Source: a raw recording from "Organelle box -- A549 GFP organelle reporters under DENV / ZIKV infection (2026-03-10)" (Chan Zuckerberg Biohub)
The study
Live A549 human lung adenocarcinoma cells, each well carrying one GFP-tagged organelle marker, were imaged in 3D every 6 h on a spinning-disk confocal, in two uninfected wells, one Dengue-virus well and one Zika-virus well per marker.

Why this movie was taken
It is one of 16 fields from the Zika well (D2) with this marker, in a collection made to follow organelles under infection; it was not chosen for its content. Left panel: GFP-tagged H2BC21, a chromatin marker, as a maximum projection that may not span the cells' whole depth (gamma 0.7; the brightest parts can saturate). Right panel: label-free phase of the same field, one plane, reconstructed from brightfield. Four frames, at 0, 6, 12 and 18 h after the first; 0.353 µm per pixel. Virus was added a few hours before filming; the exact time and dose are not given. No channel shows which cells are infected. Cells can move, divide or detach unseen between frames. Bleaching, drift and focus are uncorrected. Uninfected and Dengue movies share the layout and fixed contrast; fields of one well may overlap and are not independent replicates.

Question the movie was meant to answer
In a well given Zika virus, what happens, if anything, to the number, shape and chromatin signal of the nuclei and to the appearance of the cells over 18 h?

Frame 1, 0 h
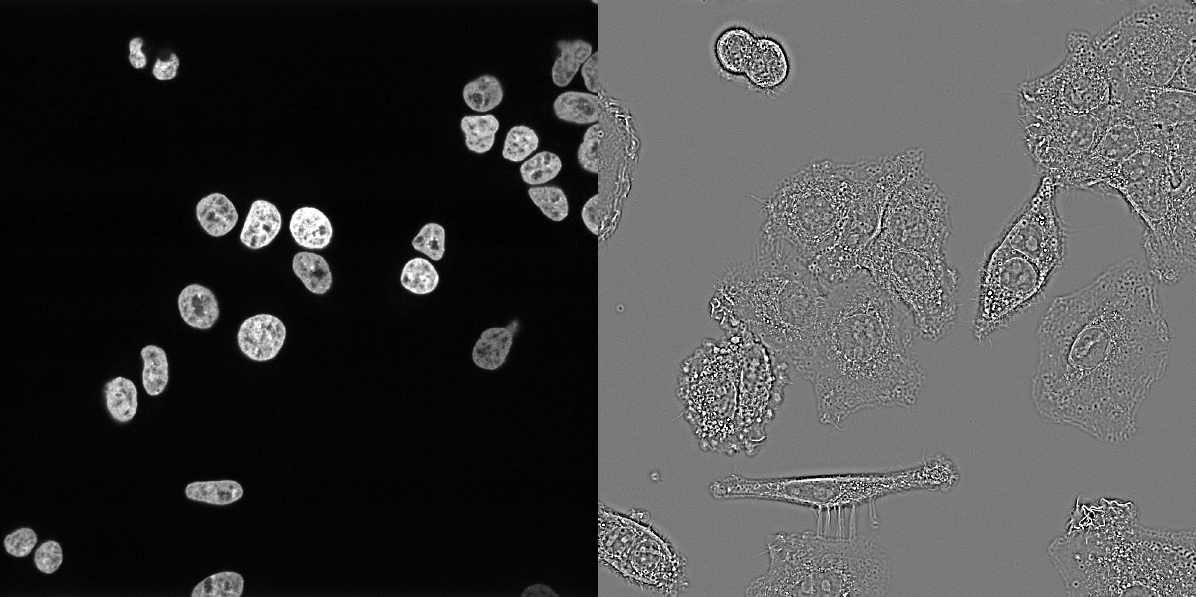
These are A549 lung carcinoma cells, an epithelial line that spreads into flat islands and divides about once a day in good culture. GFP-tagged H2BC21 is built into nucleosomes, so its signal maps the DNA: brighter where chromatin is compact, dark where nucleoli exclude it. Zika virus copies its RNA on remodelled ER membranes in the cytoplasm, so any change in chromatin would probably be indirect, through stress, cell-cycle arrest or death. The movie asks whether such changes appear over 18 h, although nothing here marks which cells are infected.

A few hours after virus was added, most cells look like healthy interphase cells. Their nuclei are smooth and oval, with textured chromatin and clear nucleolar gaps, and their cytoplasm is thinly spread. Differences in brightness between nuclei probably reflect tag expression and DNA content. The culture is still proliferating: two rounded cells pressed together hold small, compact, indented nuclei, most likely daughters finishing division, though early death cannot be excluded from one frame.

A few cells stand out. Two adjoining cells beside the central island have a coarse, knobbly surface over intact nuclei, a spindle-shaped cell trails thin fibres, probably retraction fibres, and one well-spread cell has a nucleus drawn into a tail. Stress or ordinary variation could explain these, so none can be assigned to Zika.

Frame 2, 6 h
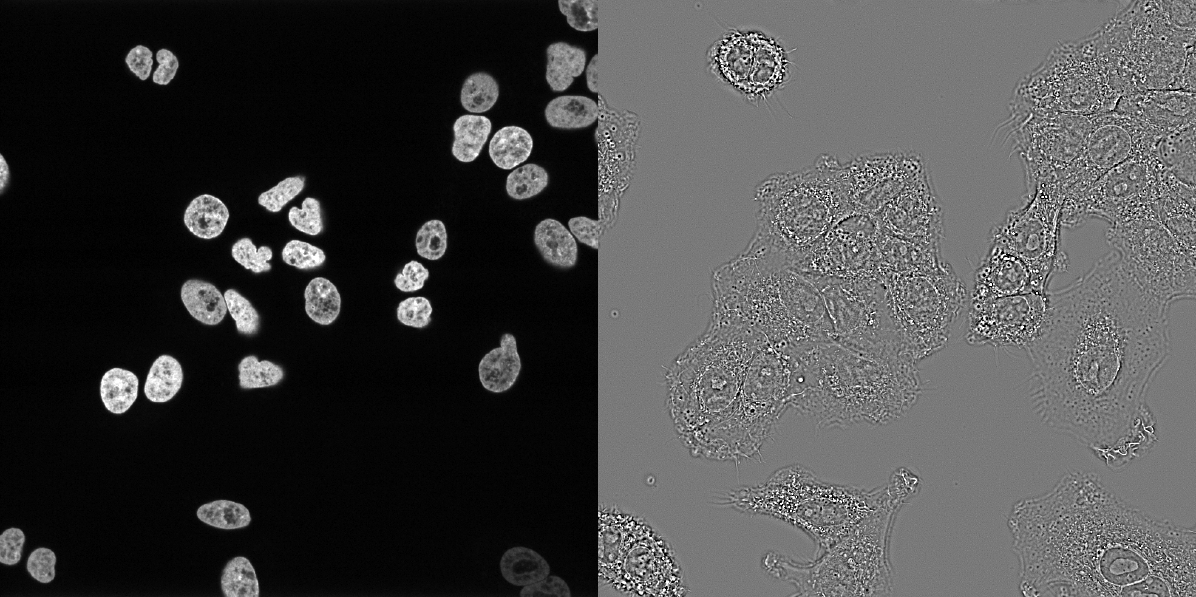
The culture is proliferating rather than dying. In the central island six nuclei have become nine, and in the small neighbouring group two have become three, which fits about four divisions completed unseen between frames. The bright, mostly large nuclei are the ones replaced by pairs of smaller, bright ones, so those parents had probably replicated their DNA. Many of these presumed daughters are notched or lobed, as often happens when the envelope re-forms around chromosomes after mitosis, and their chromatin is textured rather than collapsed, which argues against apoptosis.

The two knobbly cells have flattened, so their earlier surface was reversible. Their nuclei have also grown by about a fifth, and their total H2BC21 signal has risen about 1.6-fold, as expected if they are replicating DNA. They were already large at 0 h, so a passing contraction fits better than respreading straight after mitosis. The presumed daughters at the upper edge have larger nuclei but now share one rounded outline; failed cytokinesis or tight overlap could explain this. The tailed nucleus has enlarged and its extension has thickened into a bulge, perhaps through a weak lamina. No clear virus-induced damage is visible yet, though infected cells may still look normal.

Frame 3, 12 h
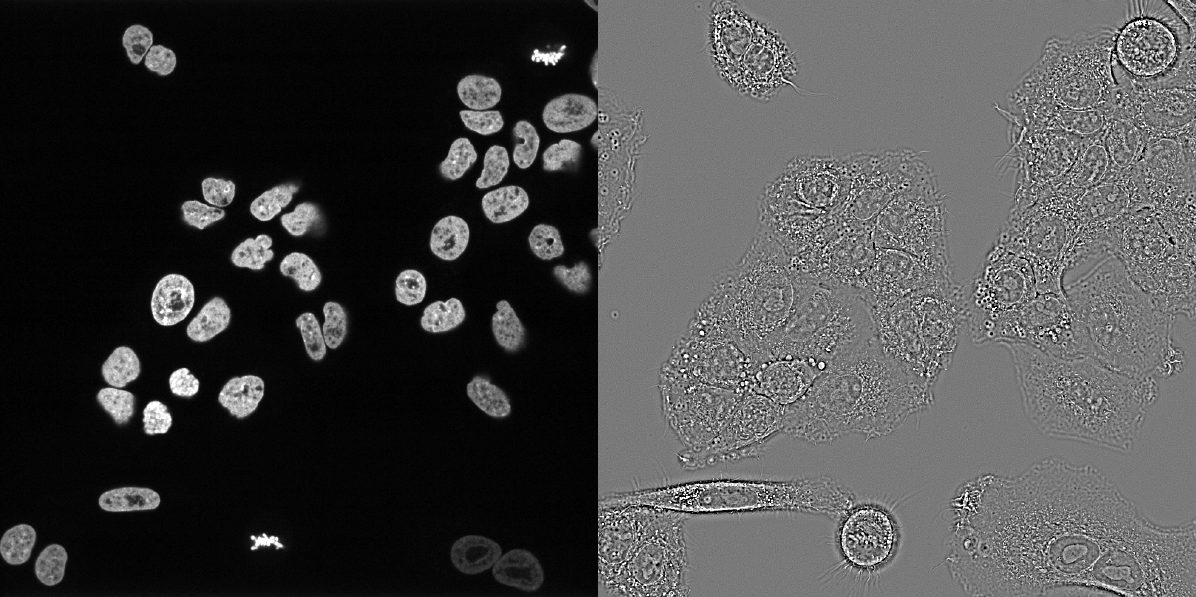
The culture is still cycling, with no sign of a population-wide block before mitosis. Two cells are caught in division: each has rounded up on retraction fibres, with chromosomes condensed into a ragged bright bar, as in prometaphase or metaphase. In the central island, counting its lower-left pair, eleven nuclei have become fifteen, fitting four unseen divisions. Both nuclei of that pair, which had enlarged by 6 h, seem to have divided. One of the resulting pairs is small, bright and granular, probably chromatin still decondensing in early G1; blebs around one of these cells leave early death possible, but its chromatin has not collapsed into smooth balls. The right-hand island divides too: two large nuclei at its free side appear to have been replaced by four smaller ones.

Two smaller nuclei in separate flat cells now replace the tailed nucleus, so that cell probably divided despite its deformity. Neither daughter nucleus has the long tail, though one narrows to a short knob, so the distortion may not be fully erased. The upper pair has spread within one outline, favouring a binucleate cell over tight overlap. In the small group, the notched daughters now have more open chromatin. Zika-induced damage is still not evident, though infection cannot be ruled out in any cell.

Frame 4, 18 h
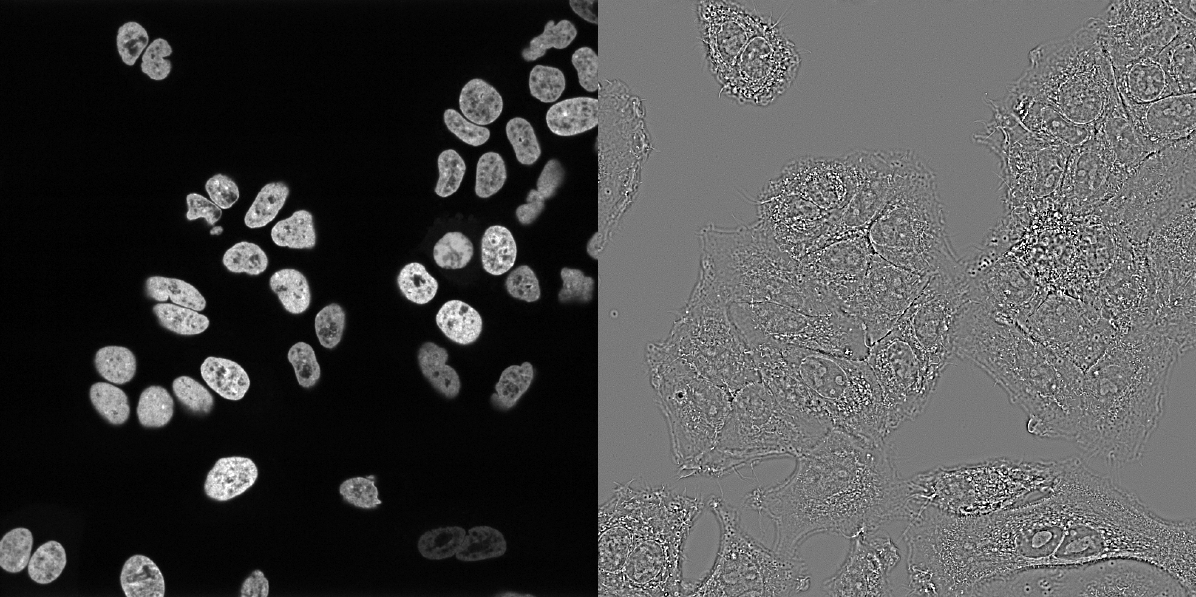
The culture is still growing, and the clearest evidence concerns recovery from division. The granular, blebbing pair in the central island has spread, with larger, smoother and dimmer nuclei, so these were early G1 daughters decondensing their chromatin rather than dying cells. Neither 12 h mitotic figure persists, so both cells probably left mitosis, although their daughters cannot be traced with certainty. The central island and the cells just below it have gone from 17 to 19 nuclei, fitting that mitosis plus one unseen division, or a cell migrating in.

One cell in the right-hand island now looks stressed. It has become dense, granular and ragged; its probable nucleus, textured at 12 h, is round with smudged chromatin, and faint H2BC21 signal fills its cytoplasm. Early death is possible, but the two knobbly cells at 0 h looked similar and recovered, and the nucleus is neither shrunken into a ball nor condensing for mitosis. Cytoplasmic H2BC21 is no proof of a damaged nucleus either: a healthy-looking cell with two nuclei, at the field edge, now carries a weaker, even haze, which may be tagged histone not yet in chromatin. Elsewhere, a small chromatin body beside a misshapen nucleus is probably a micronucleus, and a few nuclei in the right-hand island are elongated or pinched. None of this can be assigned to Zika; most cells still look healthy.

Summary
A549 cells package their DNA in nucleosomes, so GFP-tagged H2BC21 follows chromatin through the cell cycle. Chromatin condenses for mitosis, then opens as daughters rebuild their nuclei and flatten back into the epithelial island. That cycle dominated the movie. Counting edge nuclei, the field went from about 28 nuclei at 0 h to 35, 43 and 47 at 6, 12 and 18 h, roughly a one-day doubling, although cells crossing the edges blur this.

By 6 h, several bright nuclei had been replaced by smaller, notched pairs. At 12 h two cells were caught in mitosis, the right-hand island had probably divided too, and by 18 h neither mitotic cell remained arrested. The granular, blebbing pair at 12 h had smoothed and spread by 18 h, confirming recovery from division. The two knobbly cells at 0 h flattened, enlarged their nuclei and seem to have divided by 12 h, so their rough surface was a passing contraction or handling stress. One cell looked stressed at 18 h.

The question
Nuclear number rose about 1.7-fold and, apart from mitosis and its aftermath, chromatin texture stayed largely normal, with clear nucleoli. Most cells remained flat and attached, and islands expanded. No field-wide pyknosis, mitotic block, rounding or cell loss appears across the four frames. At 18 h one cell is granular and ragged, with smudged chromatin and faint cytoplasmic H2BC21, and another nucleus probably has a micronucleus.

Three uninfected fields from two wells rose about 1.6- to 1.7-fold over the same time, and two other fields of this Zika well about 1.5-fold. Uninfected cells also show notched daughters, paired nuclei in one outline, granular cells and faint cytoplasmic H2BC21, so nothing here is clearly viral. A few fields cannot exclude a small effect. Infection is unmarked, the dose is unknown and six-hour gaps hide events. Normal looks do not prove absence of virus: in another study wild-type A549 cells given a low Zika dose kept normal confluency for six days (PMC7349056).

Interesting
1. Several cells apparently hold two nuclei: the upper pair, a pair at the field edge near the spindle-shaped cell (all frames) and a faint pair in a broad, flat cell at the lower edge (6–18 h). None visibly divided again. Failed cytokinesis is likely for the upper pair, with moderate confidence; the others are less certain. Similar pairs occur in uninfected fields, so this is probably a habit of the line. A membrane dye, faster imaging and counts over whole wells, with viral staining, would test for a Zika link.

2. The tailed nucleus bulged by 6 h, then two nuclei without long tails replaced it by 12 h, one still narrowing to a short knob. Mitosis may partly reset nuclear shape by dismantling a locally weak lamina. My confidence is low to moderate, because the division was unseen. Live lamin imaging every few minutes would test it.

3. At 18 h cytoplasmic H2BC21 appears both in the stressed cell and, more weakly, in an intact cell with two nuclei. It could mean leakage through a damaged envelope in the first, or unincorporated tagged protein in either. Since uninfected cells show it too, it cannot serve alone as a sign of death. My confidence in any one cause is low. A nuclear-import reporter, a death dye and viral antigen staining could separate these and show whether the cell was infected.

